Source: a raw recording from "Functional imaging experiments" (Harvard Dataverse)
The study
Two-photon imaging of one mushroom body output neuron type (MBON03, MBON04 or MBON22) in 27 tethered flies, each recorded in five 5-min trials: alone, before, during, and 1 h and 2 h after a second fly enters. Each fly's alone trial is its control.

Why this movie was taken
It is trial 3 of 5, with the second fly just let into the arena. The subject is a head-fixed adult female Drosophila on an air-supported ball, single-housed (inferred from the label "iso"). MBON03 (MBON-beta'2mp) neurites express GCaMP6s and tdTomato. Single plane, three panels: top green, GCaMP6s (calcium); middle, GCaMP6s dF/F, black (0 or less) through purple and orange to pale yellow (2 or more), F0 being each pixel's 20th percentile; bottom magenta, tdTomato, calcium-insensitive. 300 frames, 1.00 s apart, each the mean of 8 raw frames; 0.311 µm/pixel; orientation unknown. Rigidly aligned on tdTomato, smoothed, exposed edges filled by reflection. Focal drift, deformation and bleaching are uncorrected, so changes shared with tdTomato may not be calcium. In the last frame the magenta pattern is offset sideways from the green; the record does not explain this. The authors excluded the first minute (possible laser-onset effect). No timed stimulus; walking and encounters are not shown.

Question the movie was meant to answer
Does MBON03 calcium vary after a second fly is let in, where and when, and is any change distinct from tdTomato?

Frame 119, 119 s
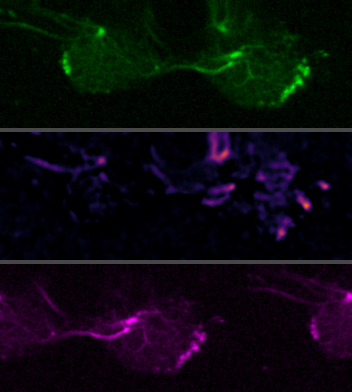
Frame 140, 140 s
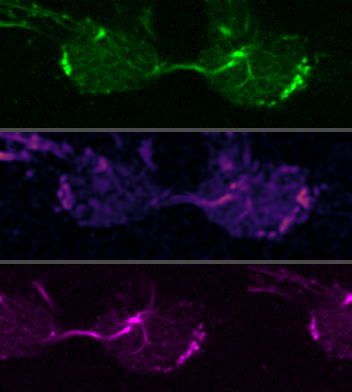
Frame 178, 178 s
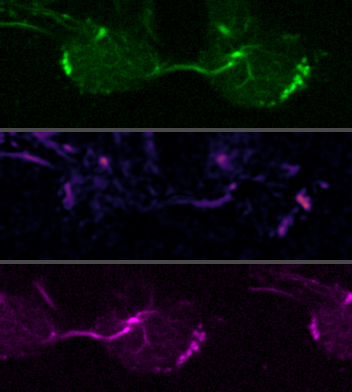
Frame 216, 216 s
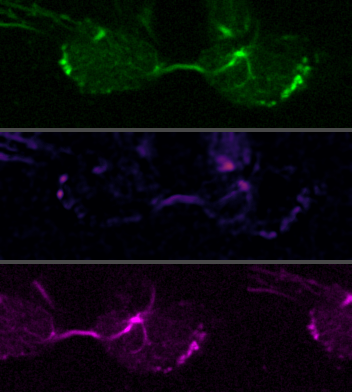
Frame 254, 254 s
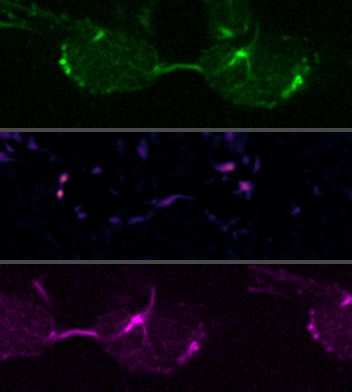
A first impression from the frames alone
The dominant arbor reverses between 180 and 197 s at closely similar slices. At 180 s GCaMP6s dF/F fills the arbor with lateral fibres while its partner is nearly dark. At 197 s the partner is the brighter one. The trunk, connecting fibre, outer varicosities and tdTomato pattern look alike in the two frames, so this is a better-controlled case than the other one-sided events (41, 240 and 297 s). MBON03 is known as one cell per hemisphere with dendrites contralateral to its soma. The two meshworks may therefore largely report two single identified neurons that usually fire together but can separate (inference). Side-specific odour, turning or dopaminergic input could do this.

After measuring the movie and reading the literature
Paired memory-neuron branches briefly light up one-sidedly
In one fly, the left and right branches of a paired memory-circuit neuron mostly brighten together, but in all five recordings one whole side also brightened for a few seconds without the other, even when the fly was alone.

MBON03 is described as one output neuron per hemisphere with its dendrite in the opposite mushroom body. The reader proposed that the two meshworks report the two cells and that dominance flips between 180 and 197 s.

First, what failed. The flip at 180-197 is not confirmed: no sign reversal of 0.10 or more occurs there. Frame 180 is not outside its depth-matched neighbours. At 197 the log left/right ratio is -0.03, ordinary for this movie; the green difference (-0.07) is mostly shared with tdTomato (-0.05). Behaviour is not frame-matched, single cells are not labelled, and only one fly was available, so cause, identity and generality are untested.

What holds: the left arbor does lead at 177-181 (+0.17 at frame 179, noise 0.014, 3rd of 240 frames, about 3 sd outside depth-matched frames). The sideways magenta offset is one fixed circular shift and was undone.

The broader idea is better supported in this fly. Left and right correlate at 0.82-0.95. What remains is organised by arbor: among 35 ways to split eight tiles, left versus right ranks first in 5 of 5 trials for the ratio, but second to fifth for tdTomato. Left lateral fibres follow the left arbor and right varicosities the right in 5 of 5, also after removing tdTomato structure. The left varicosities do so less well.

True reversals are rarer. In depth-matched frames I count 1, 0, 1, 6 and 0 in alone, before, during, 1 h and 2 h; after regressing out tdTomato structure 0, 0, 2, 4 and 0. The clearest is 1 h, frames 236 to 239, -0.24 to +0.16 with tdTomato steady within about 5%, although the slice had shifted just before, between 235 and 236.

It is not shown to be social: the side difference is as large alone (sd 0.074) as here (0.070).

Could processing make it? One plane and 8-frame averages mix depths, and the dF/F panel exaggerates edges. Tilt predicts part of the difference in 'alone' (R2 0.18-0.29), and regression removes most right-sided runs in 'alone' and 2 h (20 to 6, 18 to 4). It is unlikely to make the whole effect, since tdTomato side differences hardly track it (r -0.11 to 0.16).

Nearest known: larval MBONs that keep the side of an odour (PMC13537232). New here would be ongoing separation of the adult MBON03 arbors, in one fly. I did not find it in print, but the source paper was not found. Two separate cells should differ sometimes, so interest is moderate.

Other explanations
1. Brain tilt/focus: strong in raw green (green versus tdTomato side difference r 0.51-0.77), weak in the ratio (r -0.11 to 0.16). Sole cause about 10%; partial contributor in 'alone' and 2 h likely.
2. Projection, averaging or display: each frame averages 8 raw frames of one plane, so movement inside 1 s can mix depths and brief lags are invisible; per-pixel F0 in the dF/F panel makes edges light up with depth. This can make most of the 197 'right dominance' (about 75%). It would affect tdTomato too, so it does not readily make an arbor-bounded ratio change; 8-bit clipping is about 0.1% of pixels.
3. Pixel noise: excluded (noise sd 0.012-0.018 versus D sd 0.063-0.079).
4. Shared signal with unequal gain: corr(D, mean) 0.57 in 'alone', 0.12, 0.11, -0.11, 0.21 elsewhere; about 10%, mainly 'alone'. It does not explain opposite events 3 s apart at 1 h.
5. Other cells in the driver (MBON-beta'2mp_bilateral, MBON-gamma5beta'2a with some reporters) or local dendritic calcium: about 20%, not tested.
6. Social decoupling: L-R correlation is lowest in this trial (0.82) because the shared part is smallest (sd 0.109 versus 0.135-0.202), not because D is larger. 1 h has more reversals than the others; one fly, so no inference. About 5%.

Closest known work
Nearest: PMC13537232 (opened). Larval mushroom body: MBON-c1 and MBON-m1 keep the side of a unilateral odour, others are mixed, and unilateral MBON-m1 or MBON-a2 activation biases turning. Same: left and right MBONs can differ. Left as new: adult, MBON03, ongoing activity with no timed stimulus, both arbors in one plane.
PMC4273437 (opened): MBON-beta'2mp one cell, dendrite contralateral, main axon on the dendrite's side, minor axon ipsilateral; anatomy only.
PMC10168698 (opened): adult whole-brain imaging; mirrored components compared for turning (e.g. IPS-Y, LAL-PS, PPM2-LW); MBON03 not named in the passages read.
PMC7909955 (opened): connectome; no activity.
PMC4416108 (opened): odour responses of M4/6, hemispheres evaluated separately as independent n where possible; no left-right comparison in the passages read.
PMC10588983 (opened): neurons downstream of MBONs; no left-right MBON comparison in the passages read.

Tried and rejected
Magenta unusable after frame 40 (constant wrap, corrected). 197 s as right-dominant (balanced for all masks). Tilt as sole cause. The second fly as the cause (D as large when alone). A lag between arbors (peak at 0 at 1 s resolution). Swing counts of 0.2 or more within 18 s as a social effect (6, 6, 9, 18, 6 in trial order): one fly. My first tile comparison was partly forced by subtracting the mean; replaced by the 35-split test.

